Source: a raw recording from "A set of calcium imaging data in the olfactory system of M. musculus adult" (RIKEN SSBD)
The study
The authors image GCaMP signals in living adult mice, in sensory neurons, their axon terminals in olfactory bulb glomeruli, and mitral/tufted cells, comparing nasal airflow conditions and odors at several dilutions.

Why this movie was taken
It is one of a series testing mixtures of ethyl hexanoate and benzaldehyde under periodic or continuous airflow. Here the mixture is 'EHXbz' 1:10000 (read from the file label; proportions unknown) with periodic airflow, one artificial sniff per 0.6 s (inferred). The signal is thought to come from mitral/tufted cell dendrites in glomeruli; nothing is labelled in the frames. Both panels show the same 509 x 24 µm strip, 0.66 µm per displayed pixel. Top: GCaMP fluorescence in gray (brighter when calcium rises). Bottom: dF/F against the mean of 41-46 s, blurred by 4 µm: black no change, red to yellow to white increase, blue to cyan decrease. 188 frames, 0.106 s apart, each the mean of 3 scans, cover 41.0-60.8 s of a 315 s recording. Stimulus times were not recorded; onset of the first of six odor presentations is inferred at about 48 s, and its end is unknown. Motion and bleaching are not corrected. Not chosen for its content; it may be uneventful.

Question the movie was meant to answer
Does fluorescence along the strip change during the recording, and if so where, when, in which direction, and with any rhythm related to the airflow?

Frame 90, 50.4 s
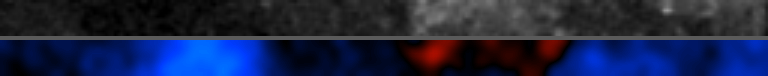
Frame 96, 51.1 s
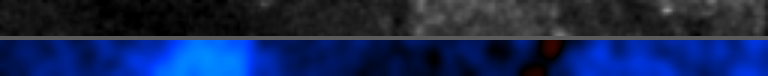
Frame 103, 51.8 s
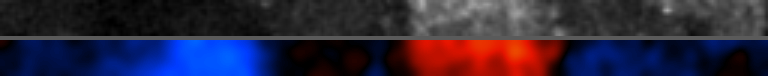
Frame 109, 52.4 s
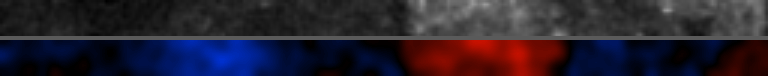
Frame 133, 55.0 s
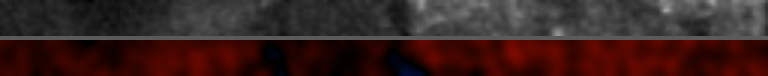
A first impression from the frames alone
One glomerulus switches from odor excitation to seconds of suppression below its airflow troughs. Frames: the dim glomerulus bursts on two odor sniffs (48.7-49.5 s), falls below average by 49.8 s while the bright glomerulus keeps pulsing, and sinks about 30% below average, deeper than any pre-odor trough. It is almost pulse-free until 51.8 s and recovers over the next several sniffs. Established: periglomerular and short-axon cells can suppress glomerular output, and GABA-B/D2 receptors can reduce sensory release. Inference: odor appears to remove the airflow-driven input this glomerulus normally receives, through presynaptic or lateral inhibition or through receptor neurons adapting to both stimuli. Excitation then suppression at one mixture dilution could be a way for odor to cancel the mechanical signal selectively.

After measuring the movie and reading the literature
After odor, one smell-map unit goes silent
In a living mouse's olfactory bulb, one glomerulus brightens strongly for about two sniffs of an odor mixture and then stays dark for a couple of seconds, hardly following the air pulses that normally drive it, while a neighbour about 170 µm away keeps responding; the same dip appeared in four of four recordings of this spot.

What could not be tested comes first: no sensory-input imaging, blockers, single odorants, blank, stimulus times or further presentations were available, so the cause is open. All four movies appear to be one field in one animal, one odor presentation each.

What is seen: before odor, the dim glomerulus (G1) brightens with every 0.6 s artificial sniff (amplitude 0.19 dF/F). Odor arrives at about 48.6 s; G1 responds on two sniffs to +61%, crosses its mean at 49.9 s and reaches -33%. Between 50.3 and 52.2 s even its highest value (-25%) is below the lowest pre-odor trough (-21%). Its rhythm falls to about 10% or less and returns over several sniffs, while the bright glomerulus and the right end keep pulsing, so the airflow continued. Landmarks hold still, and all eight sub-regions of G1 show the fall in every movie. Frame averaging cannot explain it, because the same averaging preserves G1's earlier pulses and its neighbour's.

It repeats in 4 of 4 movies. The other mixture with periodic flow gives -26% with pulses at 7-10%. In 2 of 2 continuous-flow movies, with no sniff rhythm to lose, G1 sinks 10-12% below a baseline that fluctuates by 1%. A neighbouring glomerulus, G3, dips more weakly in all four, so this is not one glomerulus alone. The first reader's idea that odor selectively cancels the mechanical signal is therefore too narrow, although continuous flow may itself give tonic drive.

What is inferred: G1's output is nearly silenced. Its lowest level agrees across movies when scaled to the two quiet reference regions, but not when scaled to the two active glomeruli, so this is only moderately supported. Loss of sensory drive fits the graded return. Inhibition from the bright glomerulus is nearly as good: under periodic flow that glomerulus stays raised past G1's half recovery, though under continuous flow it is back to baseline while G1 is still down. A simple after-effect of strong excitation is disfavoured, because the bright glomerulus is usually more excited and does not dip; in one movie the two were equal, and on a black-subtracted scale G1 was relatively stronger in two.

The kind of event is known: glutamate imaging reports biphasic responses in 3.5% of glomerulus-odor pairs, with suppression often matched by reduced input (PMC8059884). What remains is the loss and return of clean-air pulses together with the fall below a continuous-flow baseline, which I did not find in print. The probable source paper could not be read and may plot it in Figure 7/S7. I rate it a clean, repeatable new case of a known kind.

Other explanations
1. Inhibition of G1 dendrites by neighbouring glomeruli or local periglomerular cells, about 40%. For, 2 of 2 periodic movies: G2 stays above baseline until 53.6 and 54.1 s, past G1's half recovery (53.3, 53.2 s). Against, 2 of 2 continuous movies: G2 is back at 52.6 and 52.1 s while G1 is still at -0.109 and -0.091; slow inhibition could outlast it.
2. Intrinsic afterhyperpolarisation after a strong burst, about 10%. G2 is excited more than G1 in dF/F in 3 of 4 movies and in absolute change in 4 of 4, without a dip; but in movie 23 dF/F is equal (1.32 versus 1.33), and with black level subtracted G1's relative response exceeds G2's in both continuous movies (5.6 versus 3.8, 7.2 versus 3.4). So it is disfavoured, not excluded.
3. Receptor-level inhibition by one component outlasting the agonist, about 5%; needs single odorants.
4. Motion, focus, blood, bleaching, projection or display scaling, under 3%. See the controls; also recovery, glomerular outline and loss of rhythm in G1 only.
5. Odor selectively cancelling the mechanical signal (first reader): not supported as selective, 2 of 2 continuous movies fall below a flat baseline. Continuous flow may itself give tonic drive, so not fully refuted.

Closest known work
Nearest opened: PMC8059884, glutamate imaging onto mouse M/T dendrites. Biphasic responses in 3.5% (26/748) and pure suppression in 7.2% (54/748) of glomerulus-odor pairs; suppressive M/T calcium responses often co-occur with glutamate below baseline. Same: glomerulus-specific excitation and suppression at M/T dendrites. Left as new: clean-air pulses shrinking to about 10% or less and returning sniff by sniff (2 of 2), and the fall below a flat continuous-flow baseline in the same glomerulus (2 of 2); not in the passages I read.

PMC13116878 (opened, passages): basal glomerular activity partly airflow-driven; allows graded decreases; no post-odor silencing there.
PMC11908152 (opened, passages): suppressed M/T glomeruli, suppression grows with overall excitation; concentration functions.
PMC3610170, PMC8127944 (opened, passages): nothing matching.
PMC10904487 (opened by search words only): no match.
PMC4585128 (abstract): habituation after prolonged odor reflects reduced peripheral input.
PMC7198493 (abstract): depolarisation-induced silencing of receptor neurons; a lead only.

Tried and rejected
- Raw gray-panel dF/F (about -0.75) is exaggerated by black-level subtraction; replaced by the a check calibration.
- Projection, averaging, excerpting: each frame averages 3 scans over 0.106 s, about 6 frames per 0.6 s sniff. The same averaging leaves pulses visible in G1 before and in G2 during the dip, so it cannot erase G1's pulses alone. Averaging over rows is not the cause: 8 of 8 sub-regions agree in 4 of 4 movies. The excerpt shows one of six presentations, so repeatability within a recording is untested. The 41-46 s baseline cannot create a dip below all pre-odor frames.
- Motion and airflow stopping: rejected.
- Earlier claim that pulses recover before the tonic level: dropped. The gap is 0.7 s (52.6/52.5 versus 53.3/53.2 s) with a 1.2 s window and slow indicator.
- Post-dip enlargement of pulses: 1.09x and 1.27x, unequal, not claimed.
- Earlier statement that G1 is among the most strongly driven regions and G2 always more excited: the second part is narrowed (see rivals).
- The first a check script stopped at registration; rerun in a check.

